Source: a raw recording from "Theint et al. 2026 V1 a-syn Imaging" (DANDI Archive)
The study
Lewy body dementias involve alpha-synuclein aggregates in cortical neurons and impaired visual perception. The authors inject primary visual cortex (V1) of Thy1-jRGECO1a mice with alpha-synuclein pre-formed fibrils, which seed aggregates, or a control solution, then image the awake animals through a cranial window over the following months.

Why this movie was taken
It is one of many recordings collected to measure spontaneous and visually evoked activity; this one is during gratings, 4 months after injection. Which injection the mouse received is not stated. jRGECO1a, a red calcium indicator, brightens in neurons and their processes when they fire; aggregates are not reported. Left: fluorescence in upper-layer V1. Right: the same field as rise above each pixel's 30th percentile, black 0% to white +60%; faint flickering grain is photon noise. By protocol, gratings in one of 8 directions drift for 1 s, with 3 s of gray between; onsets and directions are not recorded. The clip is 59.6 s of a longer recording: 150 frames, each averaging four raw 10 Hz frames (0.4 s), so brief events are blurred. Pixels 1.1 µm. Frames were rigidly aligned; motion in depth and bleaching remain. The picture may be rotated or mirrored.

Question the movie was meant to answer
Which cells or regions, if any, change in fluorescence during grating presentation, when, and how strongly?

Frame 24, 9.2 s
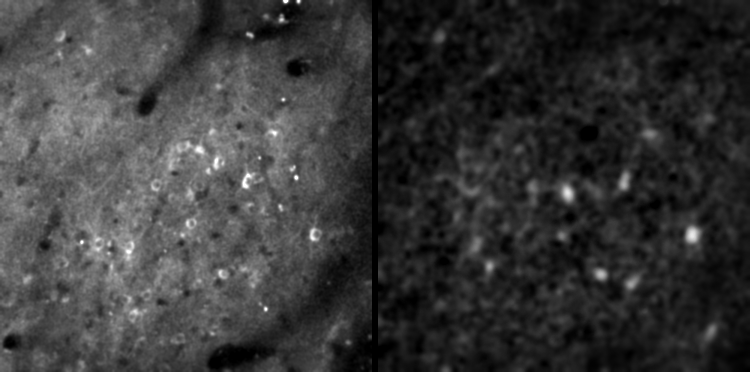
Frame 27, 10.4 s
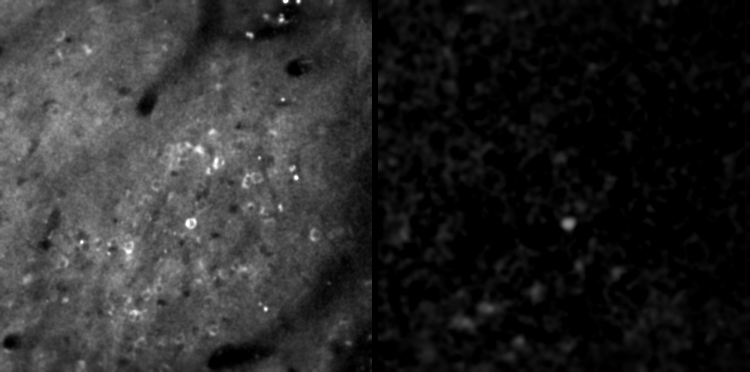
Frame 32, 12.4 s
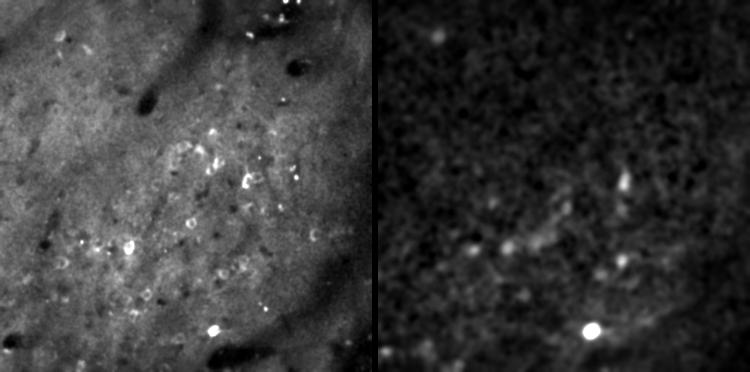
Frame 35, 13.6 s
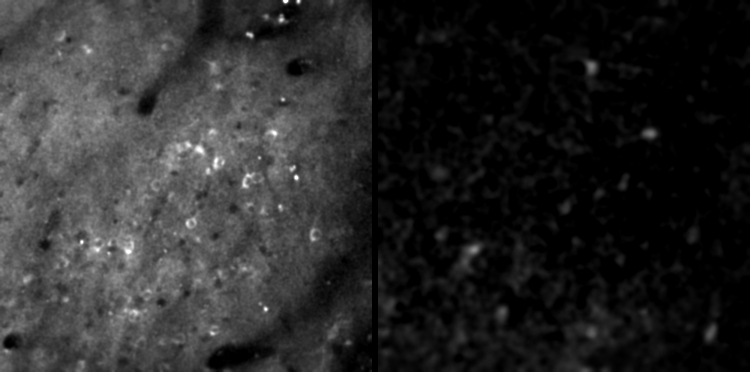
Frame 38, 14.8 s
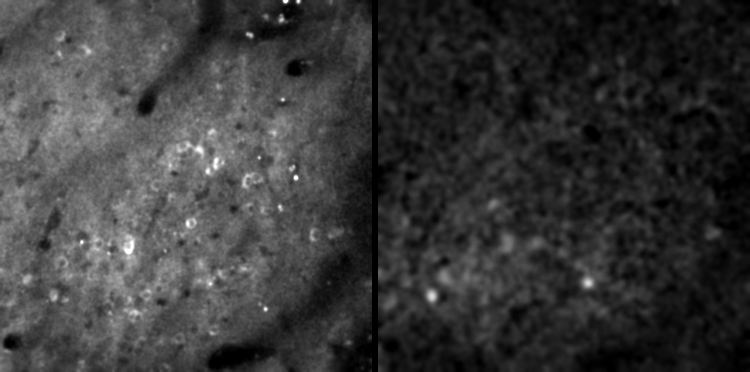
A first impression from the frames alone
One dendritic segment lights up with its presumed soma dim, at a different point of the 4 s cycle from the soma. At 3.2 s this neuron's soma and curved dendrite brighten together, which shows where the branch runs. A short streak then returns at that place at 34.0-34.4, 42.4, 46.0-46.4 and 54.4 s, with no comparable rise in the soma. All these times fall 2.0-2.4 s into the 4 s cycle. The soma stands out instead at 3.2, 35.6, 44.0 and 47.2 s, at the late or turning part of the cycle. In other work dendrites can carry local calcium events without somatic spiking, so this may be branch-level input locked to the stimulus cycle. A passing process of another cell or a small cycle-locked depth shift could look the same. I read these times from selected frames and notes, not a full trace.

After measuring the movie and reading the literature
The flashing streak probably belongs to another cell
A short streak beside a neuron's dendrite flashes in step with the 4-second stimulus cycle, but it runs along a different line and stayed dark in all four of that neuron's detected events, so it is most likely another cell's process crossing the dendrite, although no depth stack exists to prove it.

The decisive test, tracing both processes in a z-stack, cannot be run, and depth motion and raw 10 Hz traces are unavailable. Whose process the streak is remains an inference from one neuron and one streak.

When a pyramidal neuron fires, calcium enters its soma and spreads into its dendrites. At 3.2 s one neuron does this: soma and curved dendrite brighten together. The first reader saw a streak return there with the soma dim, and proposed a dendritic event, locked to the stimulus, without somatic firing.

The streak is real. It has seven events, all 2.0-2.4 s into the 4 s cycle, and none of 2000 within-cycle shuffles matched its locking. The contrast is positive in 15 of 15 cycles, though only seven produce a clear event. Cycle time is not stimulus time, because onsets are not recorded.

It is probably not that dendrite. The streak is silent in 4 of 4 somatic events. Its ridge lies at x=158.0-159.3 in 7 of 7 streak events, against 152.0-154.5 in 4 of 4 somatic events. The proximal dendrite is not raised in any of the seven streak events.

Some measurements go the other way. The proximal-dendrite mask detects only one of four somatic events, so its silence is weak evidence alone. A dendrite template is modestly raised at streak frames (1.06, interval 0.53-1.71), which overlap at the crossing could cause but which I did not separate. Soma z reaches 2.1 and 2.2 in two streak events, and three of 15 cycles give stray ridge positions. The four somatic events do begin late in or at the turn of the cycle, as the reader said, but the trace is not significantly locked (p=0.26).

Could the processing have made this? Optical sectioning merges processes at neighbouring depths, which is how a crossing can pass for one branch. Averaging to 0.4 s blurs order: the streak at 46.0-46.4 s precedes a somatic event at 46.8 s. Smoothing causes bleed-over near the crossing. The clip holds 600 of 1500 raw frames, so other events are unseen. Sharpness and sideways shift follow the cycle, but removing movement terms leaves most of the locking.

Patches locked to the stimulus frequency occur in 4 of 4 grating movies and 0 of 1 spontaneous movie; dissociation was tested only here. My reading is another neuron's process crossing the dendrite, about 87%; its parent, type and drive are untested.

The nearest opened paper, PMC6974354, found branch-specific events rare and warned of exactly this contamination. Nothing new is left beyond an example. The source preprint could not be read, and this says nothing about alpha-synuclein.

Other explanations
1. Local event in this neuron's own 3.2 s dendrite (reader's reading), about 3%. For: overlap at rows 108-115; raised dendrite template. Against: ridge offset in 7 of 7 events; streak silent in 4 of 4 soma events.

2. Local event in an unseen branch of the same neuron, about 4%. For: no z-stack excludes it. Against: that branch stayed silent in 4 of 4 soma events, including the largest.

3. Cycle-locked movement in depth bringing a process into focus, about 5%. For: sharpness (0.69, phase 3.21 s) and x shift (0.63, phase 2.58 s) are locked to 4 s. Against: x shift sd 0.08 px; locking stays 0.62-0.63 after regression. These are proxies; depth itself was not measured.

4. Noise, under 1%: 7 of 7 events at one phase, 0 of 2000 shuffles, no patches at ten neighbouring frequencies.

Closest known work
Nearest: PMC6974354 (eLife 2019; passages opened). Awake mouse V1 layer 5 with gratings: tuft branches of one neuron correlate at about 0.92, a branch of another neuron at about 0.13, branch-specific events rare. It warns that axons or dendrites of other labelled neurons can be mistaken for local dendritic signals, and excluded overlaps. Same: the pitfall found here. Differs: sparse GCaMP6, reconstructed layer 5 cells, no alpha-synuclein. Left as new: nothing beyond one more example.

PMC12121936 (eNeuro 2025; passages opened): groups subcellular regions by correlation and removes motion artefacts. Same: assigning processes by shared activity. Differs: hippocampal axons.

PMC8815790 (abstract opening only): false transients from neighbouring structures, for cell traces. PMC6664352 (abstract only): review of somatic, axonal and dendritic calcium signals.

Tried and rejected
- One mask on the distal dendrite mixed both structures and seemed to support the claim; separate masks resolved it.
- Upper-dendrite mask (rows 97-106) also locks (0.63), but lies within a few pixels of the streak; bleed-over makes it unusable.
- Single-frame ridge positions are noisy; event means used instead.
- The off-dendrite mask was placed after seeing the streak. With frames chosen by phase alone (30 frames) the result holds: streak 2.16 [1.68, 2.73], proximal dendrite 0.01 [-0.25, 0.29], soma 0.24 [-0.10, 0.61]. The phase came from the same movie.
- Link to the cell at (213,134): modest correlation, no visible connection.
- Not possible: direction tuning, raw 10 Hz traces, z-stack.

